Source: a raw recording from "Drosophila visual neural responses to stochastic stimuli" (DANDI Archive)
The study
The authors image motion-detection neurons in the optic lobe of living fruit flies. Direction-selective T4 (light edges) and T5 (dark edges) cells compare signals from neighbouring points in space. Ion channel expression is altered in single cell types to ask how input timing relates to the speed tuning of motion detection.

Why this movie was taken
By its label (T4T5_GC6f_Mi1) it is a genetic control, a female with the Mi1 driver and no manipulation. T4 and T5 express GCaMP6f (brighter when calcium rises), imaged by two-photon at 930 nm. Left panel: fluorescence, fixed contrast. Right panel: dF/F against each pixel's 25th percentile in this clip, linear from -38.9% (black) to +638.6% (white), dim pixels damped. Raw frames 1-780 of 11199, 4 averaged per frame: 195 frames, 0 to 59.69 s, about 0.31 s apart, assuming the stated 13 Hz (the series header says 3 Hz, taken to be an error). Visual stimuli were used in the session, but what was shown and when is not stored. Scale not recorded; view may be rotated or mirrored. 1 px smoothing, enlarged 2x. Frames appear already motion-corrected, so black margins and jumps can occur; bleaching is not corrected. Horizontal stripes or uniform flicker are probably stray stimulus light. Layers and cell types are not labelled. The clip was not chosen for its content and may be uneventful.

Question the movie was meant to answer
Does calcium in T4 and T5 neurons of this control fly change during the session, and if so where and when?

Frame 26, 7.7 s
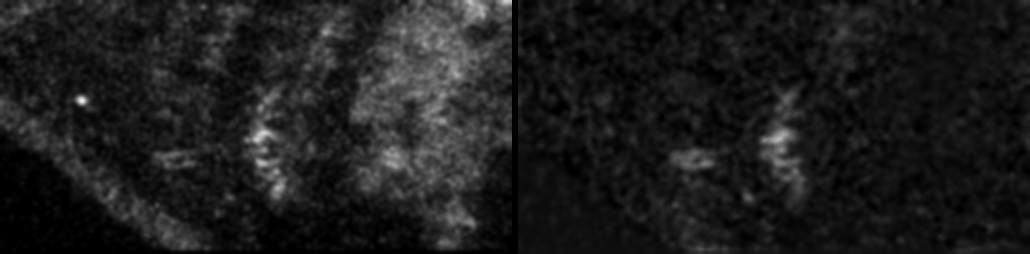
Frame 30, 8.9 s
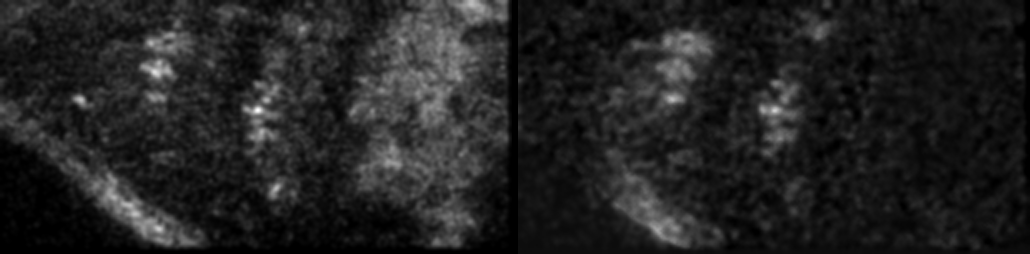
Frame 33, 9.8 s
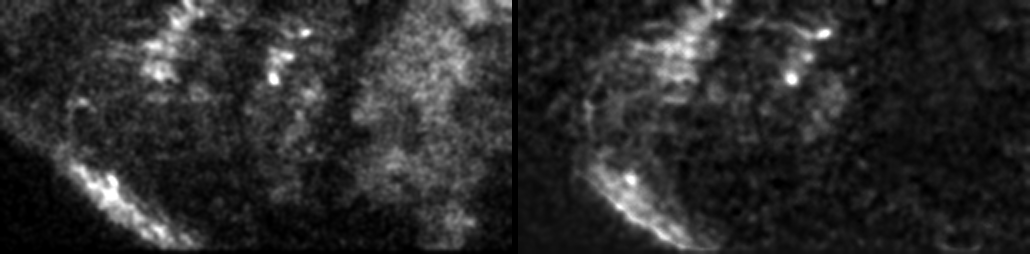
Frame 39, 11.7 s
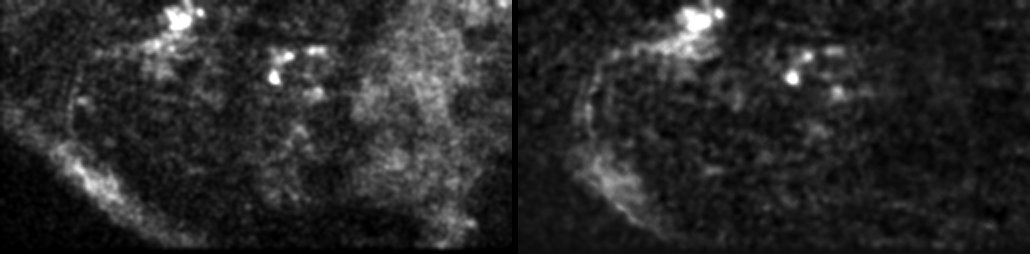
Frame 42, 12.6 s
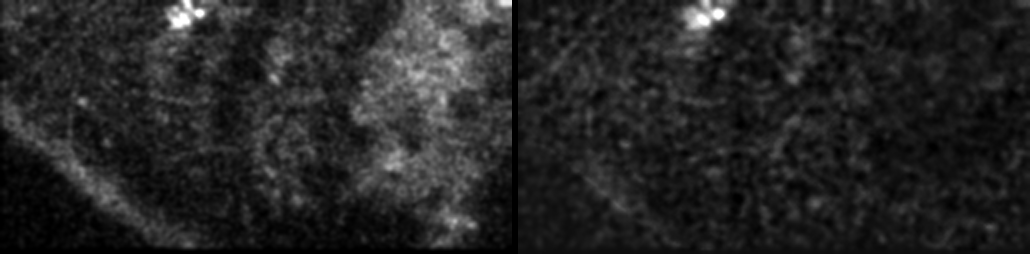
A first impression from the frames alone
The active sites fall into four parallel laminae, which could be all four lobula plate layers in order. Seen: four depths behave differently. The outer half of the outer band is driven with the strip. The inner half is clearest in the reversed responses (33.5-34.5 and 45.5-47 s). The middle band joins every response. A deeper cluster facing the broad region lights late (10.2 s, weakly 34.5 s, 58.5 s). Known: T4/T5 terminals fill four direction-tuned lobula plate layers, with the cell-body cortex beside the lobula plate. Inference: if the strip lies on the lobula side, the laminae would be layers 1, 2, 3 and 4 in that order. The notes proposed only layers 1 and 2. If so, the middle band and deep cluster would be the two vertical-motion layers.

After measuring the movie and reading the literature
Four glowing bands match known motion-sensing layers
In one control fly the motion-detecting nerve endings lie in four stacked bands forming two pairs of neighbours with opposite preferences, as the textbook four direction layers would, although in this one minute the responses alone clearly separate only two kinds.

T4 and T5 cells send terminals to the lobula plate, where four layers serve four directions: layer 1, most frontal, front-to-back; 2 back-to-front; 3 up; 4, most posterior, down (PMC5582866). The reader proposed that all four are visible and behave differently.

The test the reader named came out against the strong form. Unsupervised clustering does not return four depth-ordered groups: it joins bands 1 with 4 and 2 with 3 and mixes in retinotopic row. A held-out classifier agrees: responses separate bands 1 from 2 (0.84) and 3 from 4 (0.87), but hardly 2 from 3 (0.66) or 1 from 4 (0.64). In one minute the responses show two clear kinds, not four.

Four bands are nevertheless there. Event-free fluorescence has four depth peaks, with a dark gap between bands 2 and 3 and another before the broad region. Unstraightened, 3 of 8 row blocks show exactly four peaks and another 3 show five. Going inward from the strip, median preference runs +, -, -, + in both of two independent event comparisons, and the maps agree beyond a shifted null (rho 0.44). Row by row the full order appears in only 1 of 6 and 3 of 6 blocks, but band 1 exceeds band 2 in 10 of 12 tests and band 4 exceeds band 3 in 11 of 12. Two opposed neighbouring pairs are what layers 1/2 and 3/4 should give, and two layers alone would not produce this sequence.

The numbering is inference. T4/T5 somata lie in lobula plate cortex, and T5 dendrites in lobula layer 1 (PMC6797552). If the strip is lobula, the order is 1 to 4. The sign order is symmetric, so function cannot decide, and no stimulus log or layer marker is available. Directions, including vertical motion for bands 3 and 4, remain untested.

Two details were wrong: the deep band is strong at 24 s and not just late, and the outer band follows the strip only in its upper half.

Of five other flies, three show clear opposed bands, one weakly, one not; the full order is readable in one, and four clear static peaks in one.

Averaging and smoothing could blur bands but not create opposed ones. The broad region rises slightly at three bouts, too little to explain them. The short excerpt is the real limit.

Nothing here is new: direction sublayers of T4/T5 terminals have been imaged (PMC5047565) and are assigned routinely (PMC13211874). The source paper could not be read. What remains is a probable layer key for this recording, to be confirmed with stimulus logs.

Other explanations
1) Two functional layers, split by patchy labelling or retinotopy (about 10%). For: responses clearly separate two classes only; clustering fails at four. Against: two layers do not give the sequence +,-,-,+ in depth medians, a dark gap divides the two middle bands, and event-free frames show four peaks.
2) Four layers numbered the other way, strip being medulla layer 10 or broad region not cortex (about 10%). For: sign order is symmetric and the view may be mirrored, so function cannot decide. Against: soma-like broad region beside band 4; arched fibres from the strip enter on the band 1 side.
3) Retinotopy only, one wave over one terminal field (about 3%). For: row explains as much of the clusters as depth at k=6 and 8, and lower rows of bands 1 and 3 cluster together. Against: at the same rows neighbours prefer opposite events.
4) Artefact (about 2%). The broad region is not flat: it rises by 9.3, 3.6, 10.4, 0.8, 6.0 units at A-E on 72.5 (quiet SD 2.5), outside tissue by -0.3 to 1.7. A shared rise or scatter may therefore add a little at A, C and E, but it cannot produce opposite preferences in adjacent bands, which reach 77-83 in the mean.
PROCESSING: four-frame averaging and 1 px smoothing can blur bands together, not create gaps or opposite preferences. Prior motion correction could shift bands by pixels but not swap them by event. I used the fluorescence panel, undoing the 2x enlargement and gamma; very bright spots may clip. The excerpt (780 of 11199 raw frames) matters most: five bouts are too few to tell four directions apart.

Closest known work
Nearest: PMC5047565 (results read): two-photon calcium imaging of T4/T5 terminals with separate lobula plate sublayers for four directions, and diagonal motion overlapping the two matching cardinal regions. Same cells and kind of picture; differs in GCaMP5, gratings and known stimuli. Nothing is left as new beyond a layer key for this recording.
PMC5582866 (passages read): layer order and directions, citing Maisak 2013; directions known there, inferred here.
PMC6797552 (passages read): EM anatomy of the second chiasm, used for the numbering; no activity.
PMC13211874 (passages read): assigns T4/T5 terminals to layers A-D by location, with ON/OFF edges in four directions; same procedure, other question.
PMC6361130 and PMC5997761 (abstracts only): T4/T5 subtypes and their layers.

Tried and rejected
K-means, k=2-8: no natural k=4. Band-to-band correlations at matched rows, 0.0-0.9, did not isolate four groups. Within single row blocks depth NMI was 0.50-0.62 in the upper three, 0.27-0.34 in rows 75+. Peak-time slopes at A and C differ in sign between bands (band 4 +0.31, +0.59; others negative), so no wave direction was read from them. The first null for the maps gave nan in two movies with constant margins and was redone. A check output was cut before other4, which was rerun. Band limits were drawn by me; minima of the event-free profile on my straightened axis fall at 88, 116, 140, close to my limits. My first report said the broad region showed no common change, without measuring it; a check shows a small rise, and that statement is withdrawn. Map similarity A-E 0.61 exceeds C-E 0.40 here, in line with E repeating A, but not in other6 (0.25 v 0.51).

